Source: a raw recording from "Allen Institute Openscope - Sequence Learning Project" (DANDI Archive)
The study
Head-fixed mice on a running wheel passively watch three 2 s greyscale natural movie clips (A, B, C) while a multi-plane two-photon microscope images four visual cortical areas at two depths each. Random-order sessions come before and after training sessions (50 min of repeated A-B-C, then 20 min of random order). The project asks whether neurons come to predict a learned sequence, and whether this is common to several areas.

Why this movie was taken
It is one plane of one of many sessions, not chosen for its content, and may be uneventful. Awake female mouse 703102 (143 days; Cux2-CreERT2;Camk2a-tTA;Ai93), anteromedial visual cortex (AM), 175 µm deep, 69 min into a training session, in the random-order part; 4 earlier training sessions. GCaMP6f in upper-layer excitatory neurons brightens when a cell fires. Left: fluorescence. Right: dF/F against each pixel's clip median, 0 to +33%; flickering speckle is noise. Pixels 1.2 µm; 142 frames over 59.32 s, about 0.42 s apart, 4 raw frames averaged each, smoothed, motion-corrected by the authors. Stimuli run back to back. Grey onsets (s): -1.3, 8.8, 12.8, 16.8, 28.8, 42.8; clips fill the rest. Running speed 0 throughout.

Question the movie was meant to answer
Which cells, if any, change in fluorescence, when, and is there any relation to clip or grey-screen onsets?

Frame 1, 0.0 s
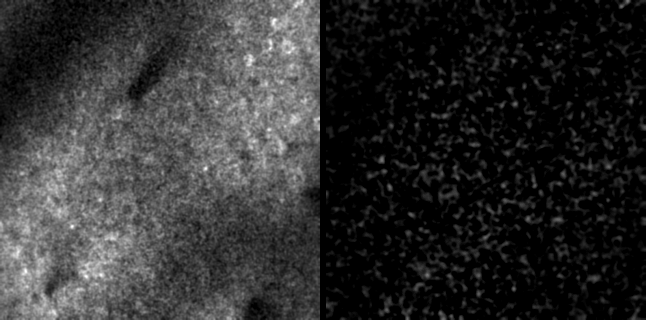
The system is a patch of layer 2/3 in AM, a higher visual area, where excitatory neurons lie in a dense felt of dendrites and axons. When a neuron spikes, calcium enters through voltage-gated channels, binds GCaMP6f and raises its fluorescence within tens to hundreds of milliseconds; the signal then decays over roughly half a second to a second, so these frames show bursts better than single spikes. The clips reach AM through V1 and other visual areas, and the experiment asks whether repeated A-B-C leaves cells anticipating the next clip. Here the order is random, so a learned prediction could be violated.

The mouse is still and has been viewing grey for about 1.3 s, and the network is quiet. Resting fluorescence comes mostly from neuropil, with few distinct somata. The elongated dark gap is probably a blood vessel, and the broader dark bands are probably shadows of vessels above, since blood absorbs light and lacks GCaMP. Against the clip median no soma rises clearly above noise: the brightest speckle is no brighter than in other silent moments, so this frame gives a quiet baseline.

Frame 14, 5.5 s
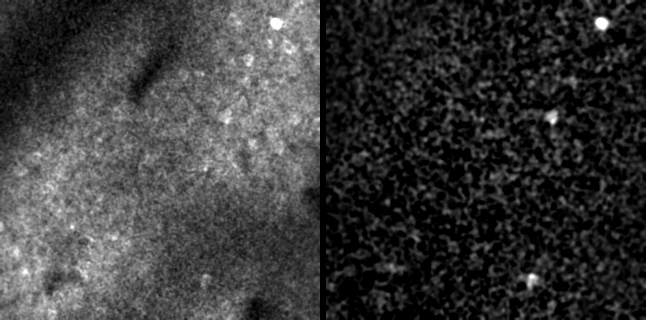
The quiet network has given way to sparse, brief firing in which different neurons take turns as clip A starts at 0.8 s and clip B follows at 2.8 and again at 4.8 s. During A, two neurons fire by 1.3 s, one near the centre and one on the right; a soma left of centre then brightens at 1.7 s and peaks at 2.1 s (about 80% above its median). Late in A, at 2.5 s, a small cluster near the lower-left dark gap and several other cells light up. A right-hand neuron peaks at 2.9 s, just as the first B begins, and a right-edge soma fires at 3.4 s. The field is then nearly silent until the soma right of centre fires strongly at 4.6 s, 1.8 s into B.

When B repeats, that right-hand neuron brightens again at 5.0 s, 0.2 s after onset, and a previously dim upper-right cell and two weaker cells follow at 5.5 s. Loss within about a second fits short spike bursts followed by calcium clearance. The same neuron firing at two B onsets suggests movie drive, although two repeats are few. The mouse did not run, so locomotion is not the cause.

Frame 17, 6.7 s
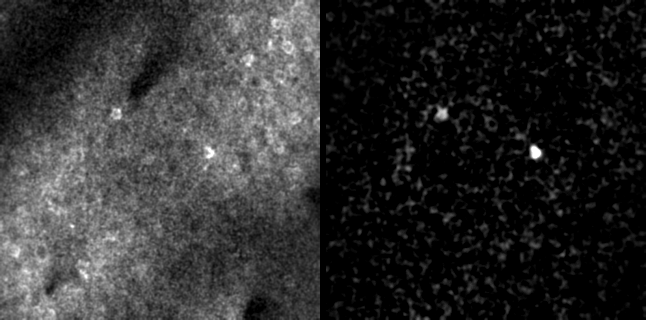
Activity passes to another small set of neurons, still without a population burst. The lower cell active at 5.5 s is back at noise by 5.9 s, as the upper-right neuron dims. The third cell, right of centre, stays lit or slightly brighter at 5.9 s, so its firing probably outlasted the others'. By 6.3 s all three are lost in noise, consistent with brief bursts and GCaMP6f's fast decay.

The neuron just below that third cell then rises, faintly at 6.3 s (about 30%) and strongly at 6.7 s (about 75%), joined by a weaker soma beside the elongated vessel gap. It is the same neuron that fired at 4.6 s. The first burst came 1.8 s into clip B, and this one begins about 1.5 s into the repeat of B and peaks at 1.9 s. It starts before clip A replaces B at 6.8 s, so A cannot have triggered it. Recurrence at the same point of two B presentations favours a preference for late B content. Learned anticipation of the switch is also possible, because in training B was always followed by C.

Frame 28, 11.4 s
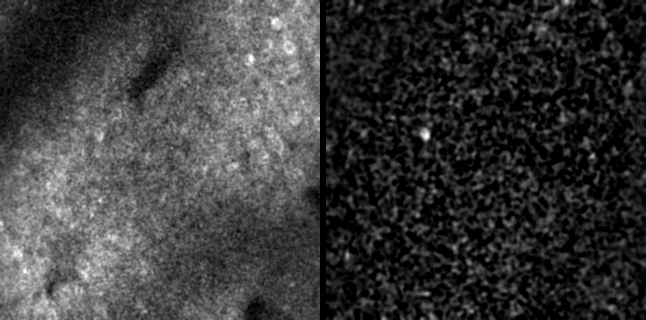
Clip A recruits several neurons in turn, the patch falls quiet through grey, and firing resumes as clip B begins. At 7.2 s, 0.4 s into A, the soma beside the elongated vessel gap strengthens and right-hand neurons fire, one of them also active 0.5 s into the first A. At 8.0 s five sources are up, including the vessel-gap soma in a second burst. At 8.4 s a neuron below the gap is strongly active and the cluster by the lower-left dark gap glows; both were also active at 2.5 s. Each time this is 1.6-1.7 s into A, so late A content probably drives them.

Grey begins at 8.8 s. Only the cluster persists into that frame, and no soma stands out convincingly at 9.3, 9.7 or 10.5 s, which fits loss of movie drive plus GCaMP6f decay. At 10.9 s the right-hand neuron that marked both earlier B onsets brightens again as B starts, and at 11.4 s a neuron below and left of the vessel gap fires. The field also brightens by about 6%, as it did at the same point of the previous B (5.5 s), so this lift is probably movie-driven neuropil.

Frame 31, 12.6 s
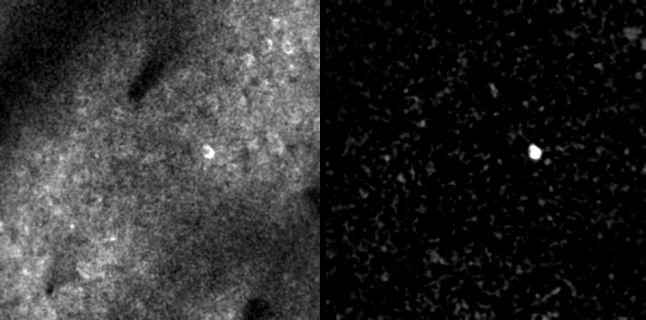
Firing stays sparse and passes through three sets of neurons during clip B, ending with one strong burst. The neuron lit at 11.4 s is nearly back to noise by 11.8 s, so its burst was brief. At 12.2 s an upper-right soma brightens as a ring, with a weaker spot in the lower field, and both fade by 12.6 s. The neuron right of centre then goes from noise to the top of the dF/F scale within one frame. Its cytoplasm stands out around a dark nucleus even in raw fluorescence, so it probably fired several spikes close together.

This is the same neuron that fired at 4.6 and 6.7 s, and again it fires 1.8-1.9 s into B. B was followed by another B, then by A, and now by grey at 12.8 s, yet the burst comes at the same moment each time. What follows therefore does not determine it; late B content, or a learned expectation that B is about to end, would explain all three. The field-wide lift has subsided while this cell fires, so the burst is not a neuropil signal.

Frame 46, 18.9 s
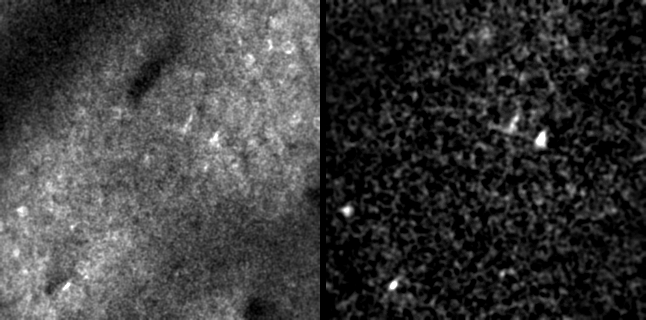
Clip B again drives its sequence, while a different set of structures fires in the grey on either side of it. The neuron right of centre decays at 13.0 s. Two small neighbouring structures brighten 0.7 s into grey and peak at 13.9-14.3 s, saturating with a thin lateral process, which suggests branches of one neuron; they are strong again at 17.2 s, soon after the next grey begins. They also flashed during A at 8.0 s, so they are not simply grey cells. A left-hand soma fires at 17.7 s, and a small elongated source by the lower-left dark gap lights from 18.1 s.

B runs from 14.8 s. The right-hand B-onset neuron fires at 15.1 s, and the right-of-centre neuron at 16.4-16.8 s, its fourth late-B burst in four B presentations. This rules out a response to grey.

At 18.9 s, as A begins, a neuron just above the repeating cell is strongly active with a thin branching process, probably dendrite, and a left-hand soma. That neuron also fired at A's onset at 1.3 and, weakly, 7.2 s, and each frame averages about 0.4 s, so an early response to A is likely. The field-wide lift may be neuropil activity.

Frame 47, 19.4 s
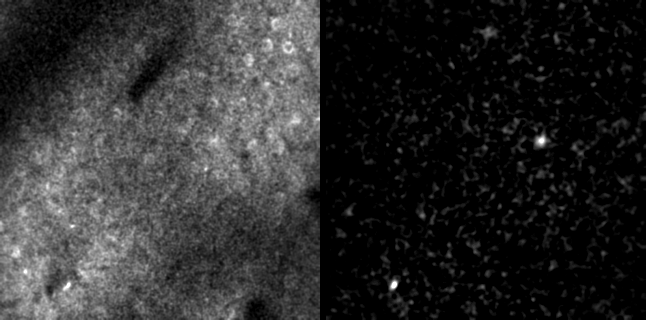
The patch settles back to two active sources about 0.6 s into clip A. The branching process and the left-hand soma lose their signal within one frame, and the diffuse lift drops from about 6% above the median to 4% below it. The tissue itself stays put: it is registered to within a fraction of a micrometre, and the vessel gap's outline varies here no more than it does through ordinary noise. The process was therefore probably active, with a calcium transient short enough to clear between frames, as expected for a thin dendrite.

The neuron just above the repeating cell remains bright but dimmer, falling from about 60% to 38%, which fits GCaMP6f decay after a burst at A's onset. The source beside the lower-left dark gap also stays lit. It began to brighten at 18.1 s, before A, so it started in grey and was not driven by the new clip. The sharp fall in diffuse signal early in A probably reflects reduced neuropil activity.

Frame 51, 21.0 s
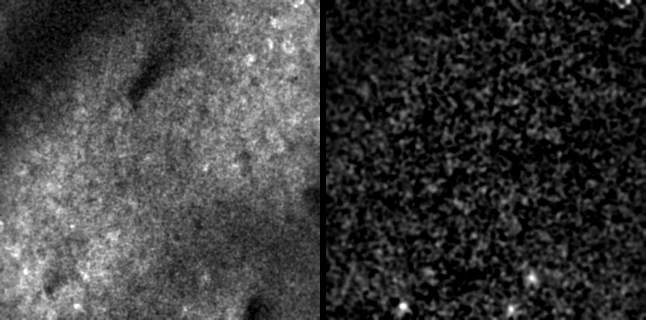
Clip A plays its activity through the patch in the same order as before. The neuron above the repeating cell is at noise by 19.8 s, and the elongated source beside the lower-left dark gap shrinks and is gone by 20.2 s. A soma left of centre lights up at 19.8 s, 1.0 s into A; it is the cell that fired at 1.7-2.1 s, at the same point of the first A. As it dims at 20.2 s, the neuron above and right of it appears, and at 20.6 s the cluster left of the lower-left dark gap brightens. Those last two also fired late in A at 2.5 and 8.4 s. The same cells following the same order across presentations point to movie content rather than spontaneous firing.

At 21.0 s clip C has just begun, and three lower-field sources and a field-wide lift of about 7% appear together. The tissue has not moved sideways, so firing and neuropil activity are the likelier sources. Each frame averages about 0.4 s, so an early response to C is possible, though activity from the end of A may also contribute.

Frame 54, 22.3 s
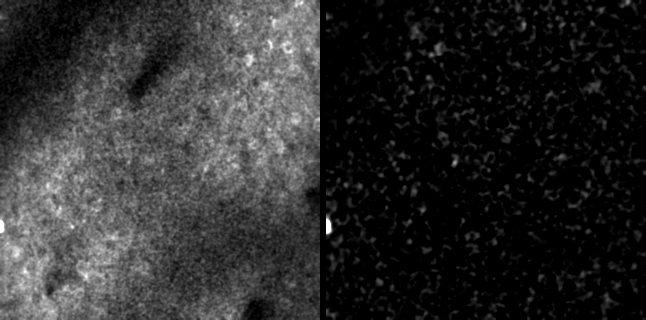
One neuron at the left edge now fires by far the strongest burst of this interval. Its cut-off soma begins to rise at 21.9 s and saturates by 22.3 s, when it also stands out in raw fluorescence, so several closely spaced spikes are likely; the tissue does not move sideways as it brightens. It builds about 1.1-1.5 s into clip C, the first C of the recording, fitting movie content or spontaneous firing rather than clip onset.

The three lower sources fall sharply by 21.5 s, but leave faint glows in place while the field-wide lift persists, as expected of brief firing that is decaying. An upper-right neuron fires at 21.5 s, about 0.7 s after the switch, late enough for a visual response, and is at noise by 21.9 s. The lift, about 7% at 21.0 and 21.5 s, falls to 2.5% at 21.9 s and is gone by 22.3 s. Since neither the registration nor the vessel outline changes with it, a neuropil response to the start of C is the likelier cause than tissue movement.

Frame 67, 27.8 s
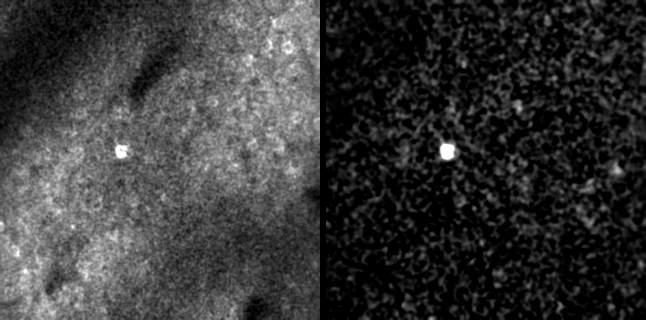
Clips C, A and C hand activity between single neurons, ending with one very strong burst. C repeats at 22.8 s, and the left-edge neuron, silent at 23.1 s, fires again from 24.0 to 24.8 s. The tissue is steady to a fraction of a micrometre, so this is a second burst, 1.2 s into its second C. At 24.4 s a soma just left of the vessel gap also fires.

A begins at 24.8 s with the left-hand soma that fired at A's start at 18.9 s. At 25.2 s the right-hand neuron of 1.3 and 7.2 s is strongly active, again 0.4-0.5 s after A's onset, so a visual response is well supported. The left-of-centre soma and the neuron that follow it in A are weak this time, so the sequence varies. A left-hand soma, a ring around its dark nucleus, is lit at 26.9 s, as C replaces A, and is lost by 27.8 s.

A neuron below the elongated vessel gap, not the one active late in A, then begins to rise at 27.3 s and reaches about twice its median by 27.8 s, 1 s into C. Its brightness even in raw fluorescence suggests several spikes, driven by movie content or spontaneous.

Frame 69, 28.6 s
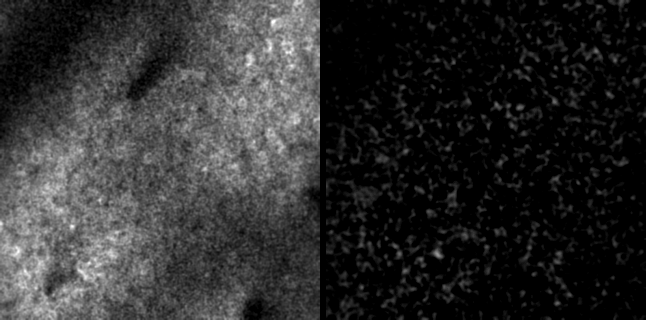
The patch hands activity to one more neuron and then falls almost silent about 0.2 s before the grey screen, so this quiet cannot be caused by grey. The neuron below the vessel gap drops from about 105% to 10% by 28.2 s. That is steep but close to what GCaMP6f allows: in hippocampal neurons its signal after a short spike train decays over about 0.4 s [PMC5138832]. Its spikes therefore probably ended early in the 27.8 s frame, and no change of focus is needed.

A soma just above and right of the lower-left dark gap then fires strongly at 28.2 s, standing out as a ring around its nucleus in raw fluorescence, and is lost by 28.6 s, so its burst too was short. It falls 1.4 s into clip C. It lies about 60 µm from the cluster active late in A, so it is a different cell, and this is its first burst. Movie content and spontaneous firing both remain possible. The left-edge neuron, which fired at this point of the two previous C presentations, stays silent, so clip-locked cells can skip a repeat. The faint spot left at 28.6 s lies elsewhere in the lower field.

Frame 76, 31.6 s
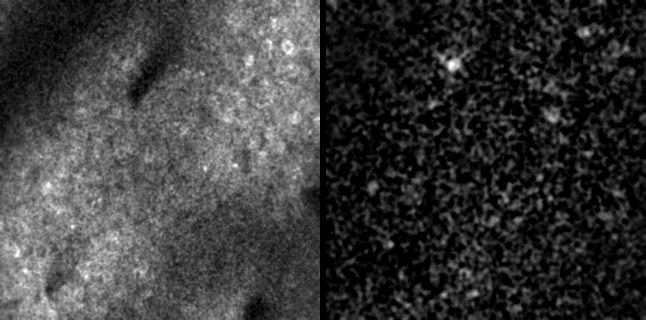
The patch stays sparse through grey, then clip B restarts firing. The faint lower-field spot of 28.6 s stays in place at 29.0 and, more weakly, 29.4 s, so it was probably a weakly active cell that began firing before grey. The small elongated source beside the lower-left dark gap, the same one lit at 18.1-19.8 s, brightens 0.6 s into grey, peaks at 29.9 s and leaves only a trace by 30.3 s. Both its episodes began in grey. The paired structures that fired in the two earlier greys after B stay silent in this grey, which follows C. At 30.3 and 30.7 s the field is nearly silent.

B begins at 30.8 s. A right-edge soma and weaker upper-right and left-hand sources appear at 31.1 s, with only a weak rise in the usual B-onset neuron. At 31.6 s a neuron just left of the vessel gap becomes strongest; it also fired at 3.8 and 15.6 s, each time 0.8-1.0 s into B, so a visual response is likely. The accompanying field-wide lift has now come at this point of several B presentations and is probably movie-driven neuropil; in V1, neuropil responses are more reliable than those of nearby cells [PMC5519560].

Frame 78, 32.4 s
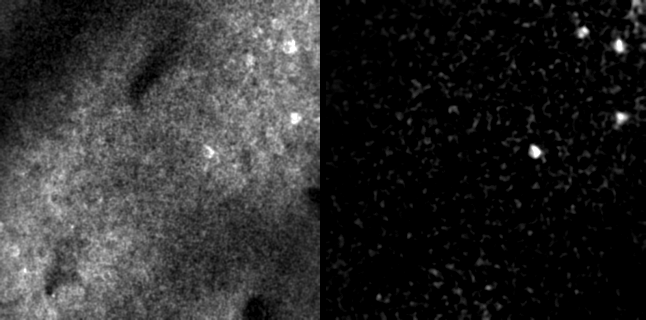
The patch moves from scattered weak activity to its most synchronous strong firing of this clip, confined to the right side. The weak upper-right soma of 31.6 s saturates at 32.0 s as a clear ring in raw fluorescence, then dims by 32.4 s. It also brightened at 12.2 and 16.0 s, so this is its third rise at 1.2-1.4 s into clip B. Three other neurons then brighten within one frame: two near the right edge and the repeating neuron right of centre. The last fires 1.6 s into B, as it has in each earlier B, so its place in this group follows from the clip. The right-edge pair did not fire strongly late in those earlier B presentations, so they may have joined by chance or respond less reliably.

The cell left of the vessel gap is lost by 32.0 s. A small elongated lower-field source lights only at 32.0 s and could be a process or a small part of a soma.

The group fires before B ends at 32.8 s, so the next clip did not trigger it. The background falls as these cells fire, so neuropil did not rise with them; the lift belongs to an earlier phase of B.

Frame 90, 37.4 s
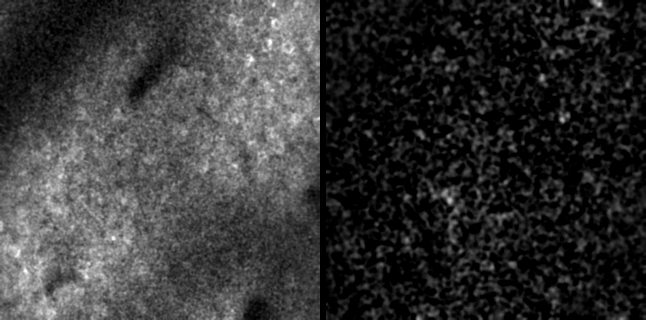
Clips C, C and B each bring back their own neurons, between long quiet spells. The right-edge pair is gone by 32.8 s, when the right-of-centre neuron is at its brightest (about 80%), and only a trace of it remains by 33.2 s. Two C clips run from 32.8 s. The left-edge neuron saturates at 34.1-34.5 s and fires again at 36.2 s, 1.3-1.4 s into each C, as at 22.3 and 24.0 s. It has now fired in four of five C presentations and only late in that clip, which supports tuning to C content. A soma just left of the vessel gap fires at 36.2-36.6 s; it also fired at 24.4 s, and both times this was the second of two successive C clips.

B returns at 36.8 s. The B-onset neuron fires at once, at 37.0 s (about 60%), with a weaker lower cell, and both are fading at 37.4 s. The diffuse lift then rises again, 0.6 s into B. The vessel outline does not change with it, so neuropil activity explains it better than focus. A soma left of centre glows weakly there, and the other faint spots are too weak to call firing.

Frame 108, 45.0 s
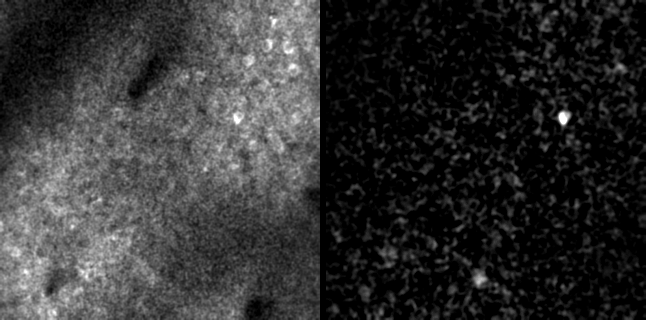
The patch keeps replaying clip-specific bursts, then falls quiet in grey. The right-of-centre soma saturates at 38.7 s, 1.9 s into B, with a ring of cytoplasm in raw fluorescence. It is the repeating neuron, firing late in its sixth B of six, with C following this time, so the tie is to B and not to grey.

C runs at 38.8 and 40.8 s. At 39.1 s a soma left of centre fires strongly (about 70%) amid a field-wide lift, and at 39.5 s a lower source follows. The left-edge neuron fires at 40.0-40.4 s and more weakly at 42.1-42.5 s, again 1.2-1.3 s into each C. A right-hand soma fires at 41.6 s, mid-clip.

Grey starts at 42.8 s, after C, and no soma stands out at 43.8 s; the paired structures that fired in grey after B stay silent. At 45.0 s the B-onset neuron saturates, with the same weaker lower cell as at 37.0 s. B began 0.2 s earlier, but the frame averages about 0.4 s, and this pairing has now followed B's onset after both C and grey. A fast response to B is therefore likelier than spontaneous firing in grey.

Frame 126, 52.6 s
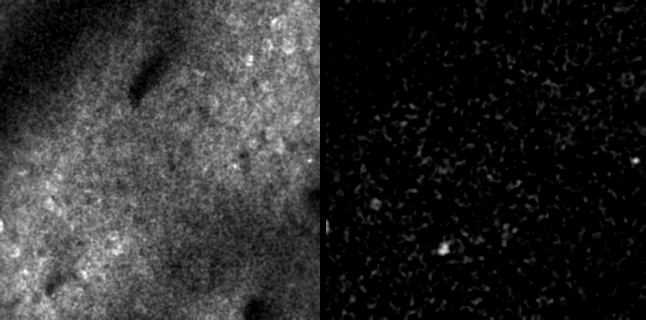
Clips B, B, A and C run without grey, and each brings back its own neurons. The right-of-centre neuron saturates at 46.7 s and again at 48.4-48.8 s, 1.6-2.0 s into two successive B clips, so it has fired late in all eight B presentations. Within the second B, an upper-right soma and a right-edge cell fire at 47.5 s, 0.7 s in, and the upper-right ring soma at 48.0 s, 1.2 s in, as in earlier B clips. A left-hand neuron joins at 48.8 s.

A starts at 48.8 s. The left-hand and right-hand A-onset neurons fire at 49.2 s, the soma left of centre at 50.1 s with a new one right of the vessel gap, and the lower-left cluster at 50.5 s, the order seen in earlier A clips. The patch therefore carries a timed sequence for a familiar movie.

C starts at 50.8 s. The B-onset neuron brightens at 50.9 s although no B came; in training B always followed A, so this could be misplaced anticipation, but it is a single case. A left-hand soma saturates at 51.7 s. The left-edge neuron fires at 52.2 s, 1.4 s into C as usual, and is fading at 52.6 s, when a lower-field cell is moderately active.

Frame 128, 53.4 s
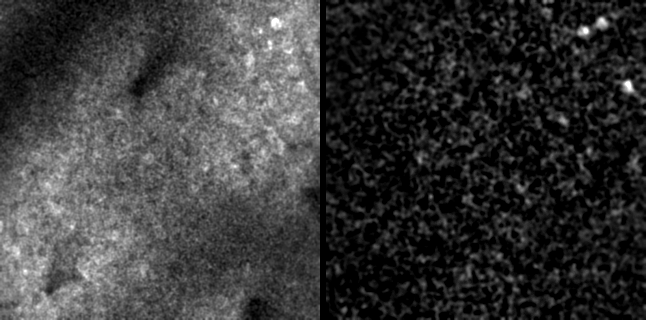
Clip B begins at 52.8 s and starts its usual sequence. The lower-field cell, the small right-edge source and the left-edge neuron are lost by 53.0 s, so their bursts were ending. The B-onset neuron, right of centre, then saturates within one frame. Only 0.2 s has passed since the switch, but the frame averages about 0.4 s and this cell has fired at the start of nearly every B, after grey, A, B or C. A fast visual response is therefore the best reading. Anticipation cannot explain most of these bursts, because the order is random.

By 53.4 s that neuron leaves only a trace, as a neighbouring upper-right pair and a right-edge source light up. The right-edge source and one of the pair also fired together at 47.5 s, again 0.6-0.7 s into B, which makes a visual response likely. The field-wide lift returns at this same phase of B. The vessel gap and the lower-left dark gap vary no more than usual, so movie-driven neuropil explains the lift better than axial movement. One of the pair was already outlined at rest and now stands out in raw fluorescence.

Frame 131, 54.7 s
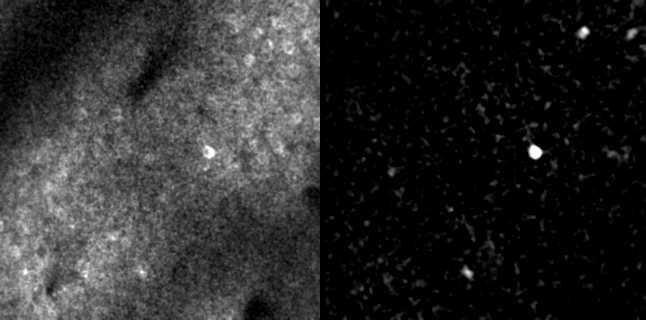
Clip B continues in its usual order, first the upper-right ring soma and then the repeating neuron right of centre. The upper-right soma, already rising at 53.4 s, saturates at 53.9 and 54.3 s as a ring in raw fluorescence and falls to half by 54.7 s, so it probably fired over several hundred milliseconds. It has fired 1.0-1.5 s into several earlier B clips, so a visual response is likely. Its neighbour of 53.4 s is lost by 53.9 s; it has always been briefer, firing about 0.7 s into B, so this loss fits the end of its own burst.

The neuron right of centre goes from noise at 54.3 s to saturation at 54.7 s, with a ring of cytoplasm around its nucleus. This is 1.9 s into B, and it is the same neuron that fired late in every earlier B; A follows this time. Weaker upper-right-corner and lower sources appear too. The background falls from about 5% above the median at 53.4 s to 6% below it, the decline seen late in many B and C clips. The tissue stays registered and the vessel outline does not track this fall, so it probably reflects neuropil activity ebbing.

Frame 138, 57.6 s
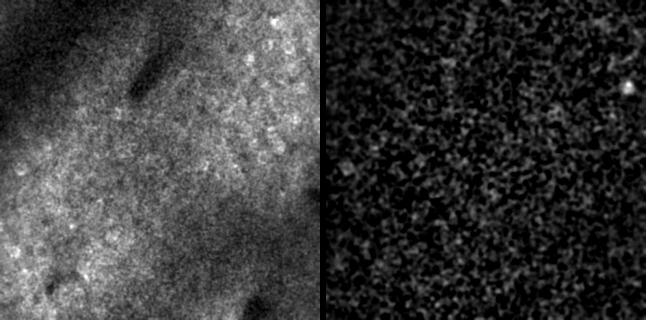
Clip A runs through its whole sequence and B takes over. As the right-of-centre cell drops to a trace at 55.1 s, a thin process above it glows faintly, possibly its dendrite. The right-hand A-onset neuron, below and to its right, saturates as a ring 0.3 s into A, as it has near the start of every A, and decays to about 20% by 55.5 s. The soma left of centre follows at 56.0 s and the one above and right of it at 56.4 s, a clear ring, while the first fades. At 56.8 s the lower-left cluster is bright. This is the A order seen earlier, so movie content is the likely driver.

The B-onset neuron is also bright at 56.8 s, as A gives way to B, and still lit at 57.2 s. The frame spans the switch, so its first spikes could be a fast response to B or could precede it; B follows A in the trained order, so anticipation is possible here. At 57.6 s the right-edge soma fires, as at the same point of earlier B clips, with the field-wide lift of about 6%. That lift again comes without a change in the vessel gap, so movie-driven neuropil is likely.

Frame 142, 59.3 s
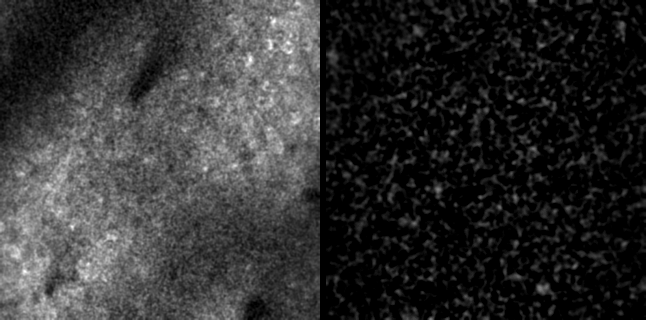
The patch ends with one more late-B burst, then near silence. The right-edge source is lost by 58.1 s, when only a faint left-hand spot remains. The neuron right of centre goes from noise to saturation at 58.5 s, with a ring of cytoplasm in raw fluorescence, stays bright at 58.9 s and is gone by 59.3 s. Its rise, 1.7 s into B, precedes the 58.8 s switch to C, so the new clip did not trigger it. It has now fired late in all ten B presentations, and not in the middle or late part of any A, C or grey. Its loss within a frame fits GCaMP6f decay; the tissue shows no sign of moving.

Across the minute the patch carried a sparse but repeatable code. A, B and C each recruited their own neurons at set delays, and the field-wide neuropil signal rose about 0.7-1.0 s into B. Visual drive by movie content explains this most simply. Because training always placed C after B, the late-B neuron could also express learned anticipation, and one plane recorded after training cannot separate the two.

